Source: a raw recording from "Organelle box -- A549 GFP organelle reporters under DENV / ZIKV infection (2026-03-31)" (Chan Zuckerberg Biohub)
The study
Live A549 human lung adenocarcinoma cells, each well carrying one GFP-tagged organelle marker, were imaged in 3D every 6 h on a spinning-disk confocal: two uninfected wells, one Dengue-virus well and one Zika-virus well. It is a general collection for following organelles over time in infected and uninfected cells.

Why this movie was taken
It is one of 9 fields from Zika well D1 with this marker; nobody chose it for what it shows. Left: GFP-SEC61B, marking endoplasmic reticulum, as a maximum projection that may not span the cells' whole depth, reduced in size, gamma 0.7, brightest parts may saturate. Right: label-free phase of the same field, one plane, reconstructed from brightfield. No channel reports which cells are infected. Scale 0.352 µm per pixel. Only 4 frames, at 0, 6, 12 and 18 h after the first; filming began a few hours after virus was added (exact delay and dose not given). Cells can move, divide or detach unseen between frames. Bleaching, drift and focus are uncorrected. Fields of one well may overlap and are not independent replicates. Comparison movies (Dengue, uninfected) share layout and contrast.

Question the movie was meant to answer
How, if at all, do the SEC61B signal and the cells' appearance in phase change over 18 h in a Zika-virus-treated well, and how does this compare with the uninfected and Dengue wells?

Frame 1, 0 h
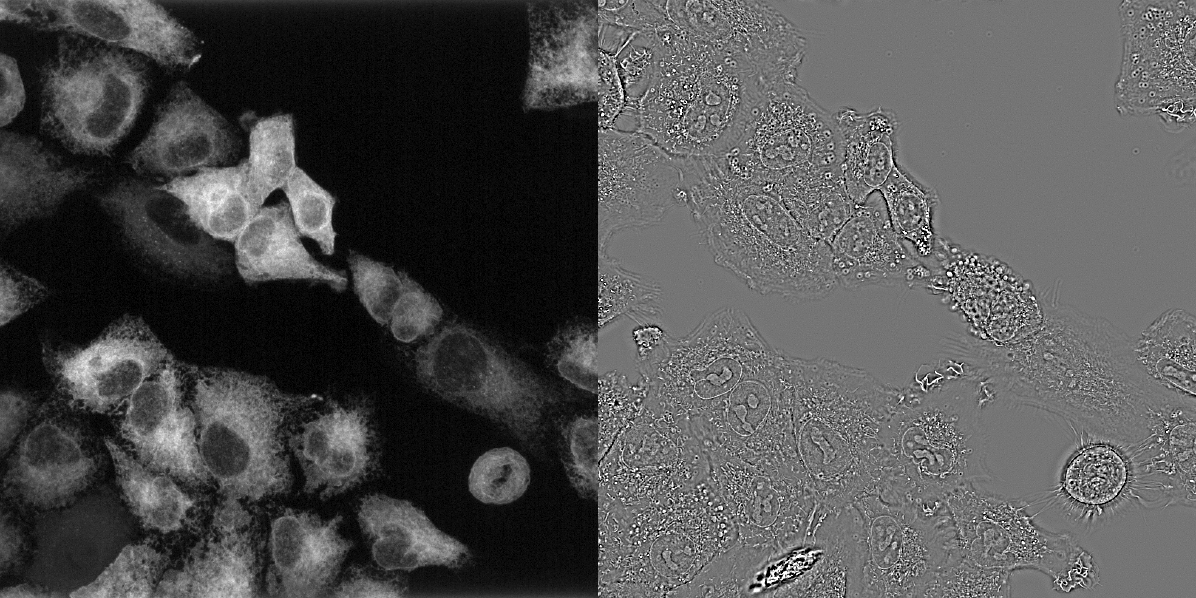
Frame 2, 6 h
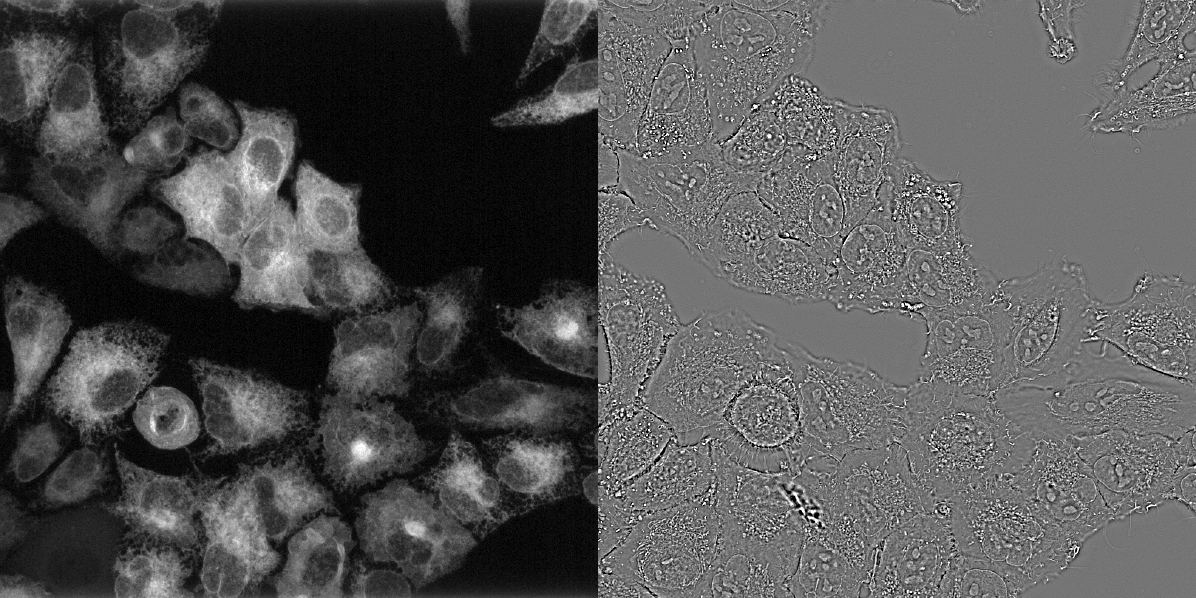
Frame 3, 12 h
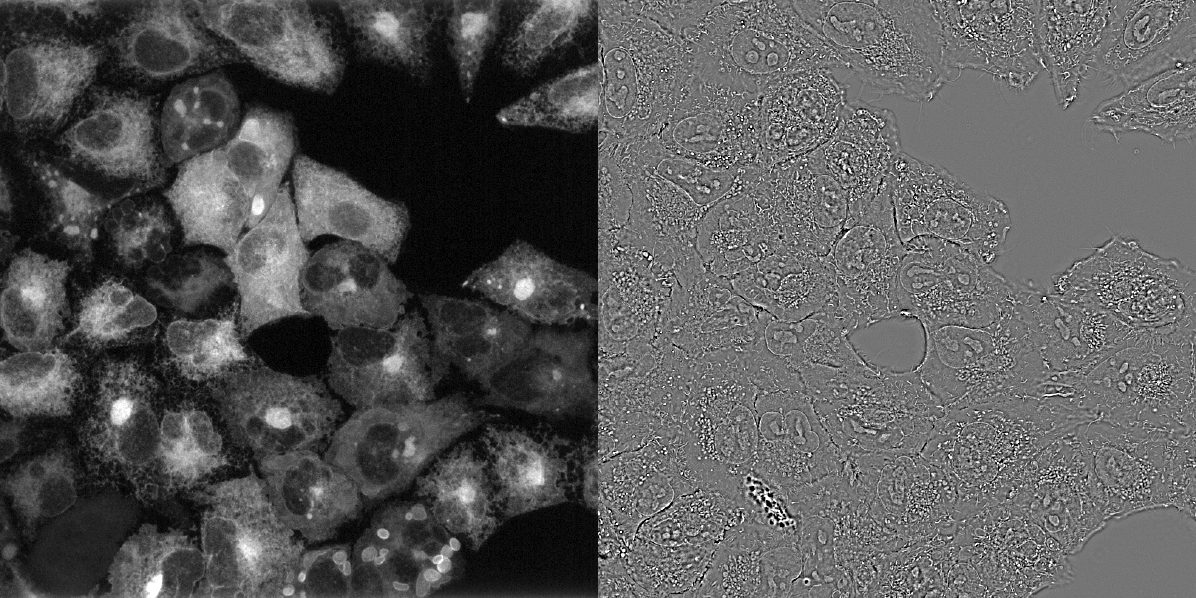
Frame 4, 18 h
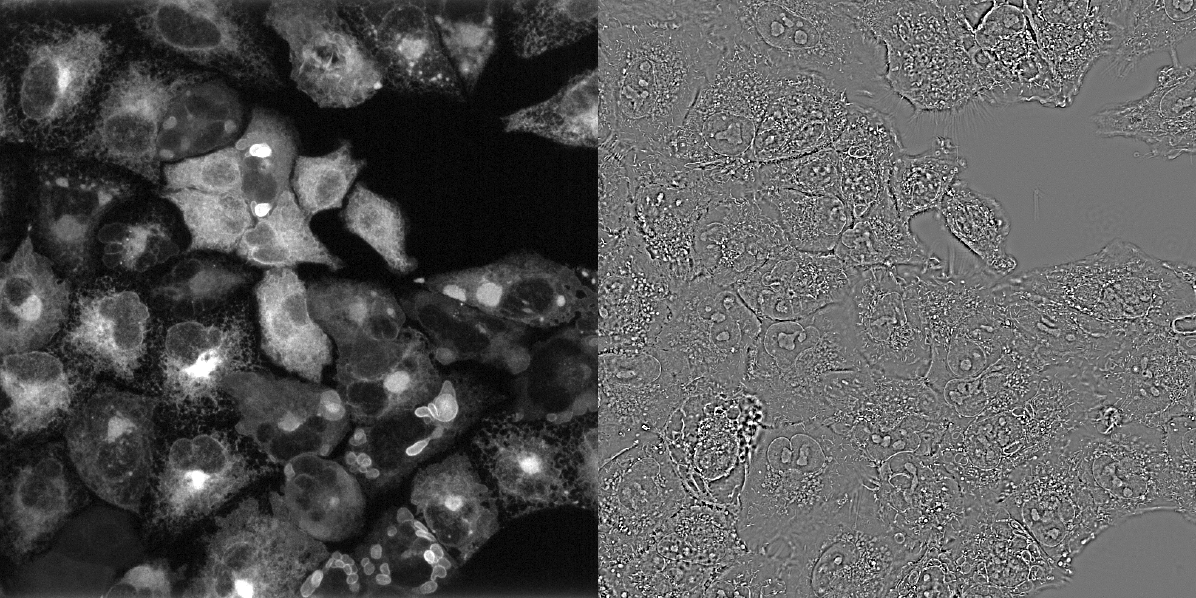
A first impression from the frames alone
Two classes of ER mass: ragged masses continuous with a lacy network, and smooth, sharply bounded masses in mesh-free ER. At 18 h two cells carry intense masses with streaky edges that run into a preserved peripheral mesh and a crisp nuclear rim. Their immediate neighbours carry smoother, sharply outlined bodies, some with a rim, in dim, homogeneous ER. The notes treat these mostly as degrees of one condensation. The edge of the mass and the state of the mesh seem to change together, which could mean a maturation step in which condensed ER segregates from the parent network. Two alternative endpoints, or infected versus bystander-stressed cells, would also fit. The order is inferred, because cells are sampled only every 6 h.

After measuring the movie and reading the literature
Condensed ER masses: one continuum, not two classes
In Zika-treated cells the endoplasmic reticulum gathers into a bright lump beside the nucleus, but across 36 cells how sharp the lump was did not depend on how lacy the surrounding network remained, which argues against two separate kinds of lump.

The endoplasmic reticulum of Zika-treated A549 cells condenses beside the nucleus, and both cells the first reader singled out look as described. At 18 h they carry clipped, streaky masses in nuclear notches with a lacy periphery, next to cells with dim, flat ER and cells with hollow, rimmed bodies. Masses also appear in both other Zika fields and the one Dengue field opened; compact peaks stay few in two uninfected fields.

No test of cause was possible: there is no infection channel, photobleaching, fast imaging or z-stack. What could be tested is whether edge and mesh go together, and they do not. In 36 compact-mass cells of three Zika fields, edge sharpness and mesh texture were uncorrelated (rho 0.01; unsaturated 0.03; automatic annulus -0.07), a median split gave nine cells per quadrant, and one cluster fitted better than two. Each field has a smooth, sharply bounded mass in clear mesh. The texture score separates extremes (0.41 against 0.07), but patches were hand placed and unblinded, and 36 cells cannot exclude a modest link.

Some results favour the first reader. Masses in mesh-rich cells were less convex (rho -0.38, p 0.02, uncorrected). Between 12 and 18 h masses sharpened in 9 of 12 position-matched cells and became more convex in 8, though clipping inflates three of the nine. Smoothing with time is therefore plausible. It is not tied to mesh loss: the two of 12 cells that lost over half their mesh texture began with smooth, bright masses and ended with dimmer, blunter ones, one also with a rimmed body. Both named cells had only diffuse perinuclear ER at 12 h, so their masses are recent. Overall texture fell in 9 of 12 cells, not significantly (p 0.11), and rose in three. Whole-field texture did not fall in Zika fields at all.

Maximum projection, cell thickness and clipping could produce part of this. Uninfected cells reach the same low texture (0.066), T1 lies by debris in phase, and the named masses are saturated. Projection is a weaker account of T2, whose patch brightness did not change.

The best reading is one asynchronous course of condensation. Nearest known work is live imaging of Zika and Dengue gathering ER into perinuclear replication compartments while the network thins (PMC10754076); identity of these masses with such compartments is inferred. What remains possibly new is a late flattened state with rimmed bodies: 10 such cells had lower texture than 36 others (0.115 against 0.153, p 0.024), but three did not, and a probable conversion, T4, rose in texture.

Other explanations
1. Two classes or a switch-like segregation, about 10%. For: striking cells at 18 h; solidity trend (rho -0.38, uncorrected p 0.02); sharpening in 9 of 12 cells. Against: no edge-mesh link in 36 cells, one-cluster BIC, 3 counterexamples, and 2 of 2 cells with the largest mesh loss became blunter. 
2. Infected versus bystander-stressed endpoints, about 10%. For: heterogeneity; no infection channel, so not tested. Against: masses rise in 4 of 4 virus-well fields but hardly in 2 uninfected ones; 2 cells pass from mesh plus smooth mass to flat ER. 
3. Thickness, maximum projection and clipping as the whole cause of apparent mesh loss and edge differences, about 15%; probably a contributor. For: low texture in uninfected cells; T1 lies by debris in phase at 18 h; named masses are clipped. Against: T2 loses texture at unchanged patch brightness, 0.141 to 0.139. Cannot be settled without z-stacks. 
4. Separate late swelling or fragmentation giving hollow rimmed bodies; compatible with the main explanation. For: 10 rimmed-body cells, texture median 0.115 vs 0.153 in 36 others, p 0.024, unblinded. Against: 3 of 10 lie at 0.159-0.161, above that median; in T4 (uncertain identity) texture rose from 0.124 to about 0.16 as rimmed bodies appeared.

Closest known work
NEAREST: PMC10754076 (passages opened): live SIM/STED of an ER reporter in Zika-infected HeLa; ER clusters grow, merge and converge into perinuclear main replication compartments (50-300 µm²) with NS proteins and dsRNA, rising from 16 hpi; ER network sparser; Dengue similar. Same: condensation, place, thinning network, both viruses. Differs: cell line and reporter; infection verified there, not here. Left as possibly new: mesh flattening with mass dimming (2 cells) and rimmed SEC61B bodies (10 scored cells), not described in the passages read. 
PMC7708840 (opened): Sec61β-GFP, Zika-infected U87, fixed at 48 h; dense crescent-shaped central tubular matrix with dsRNA; no sequence. 
PMC13288479 (opened in passages): Zika/WNV in A549; replication vesicles and modified ER cluster at the MTOC as an aggresome; same cell line, fixed. 
PMC9640912 (opened): live Dengue infection, U2OS; perinuclear ER signal rises over 20 h. 
PMC8699624 (abstract only): toroidal Zika viroplasm organised by microtubules. 
PMC8026990 (abstract only): strong ER stress forms Sec61-containing whorls, a possible alternative make-up of the bodies.

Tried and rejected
Whole-field texture did not detect the mesh-poor cells: medians at 18 h were higher in Zika fields (0.140-0.153) than uninfected (0.122-0.128), opposite to mesh loss if read literally; it mixes nuclei, thickness and growing contrast, so it neither supports nor refutes per-cell loss. The first patch set sat too near the mass in named cells; peripheral patches gave 0.299 and 0.210 instead of 0.185 and 0.139, with the same null edge result. T12 still fell from 0.322 to 0.209 on peripheral patches, so the mesh in a named cell is reduced, not untouched. Unsaturated subset and automatic annuli also null for edge. Bleaching rejected as sole cause of dimming. Other listed fields were not opened.

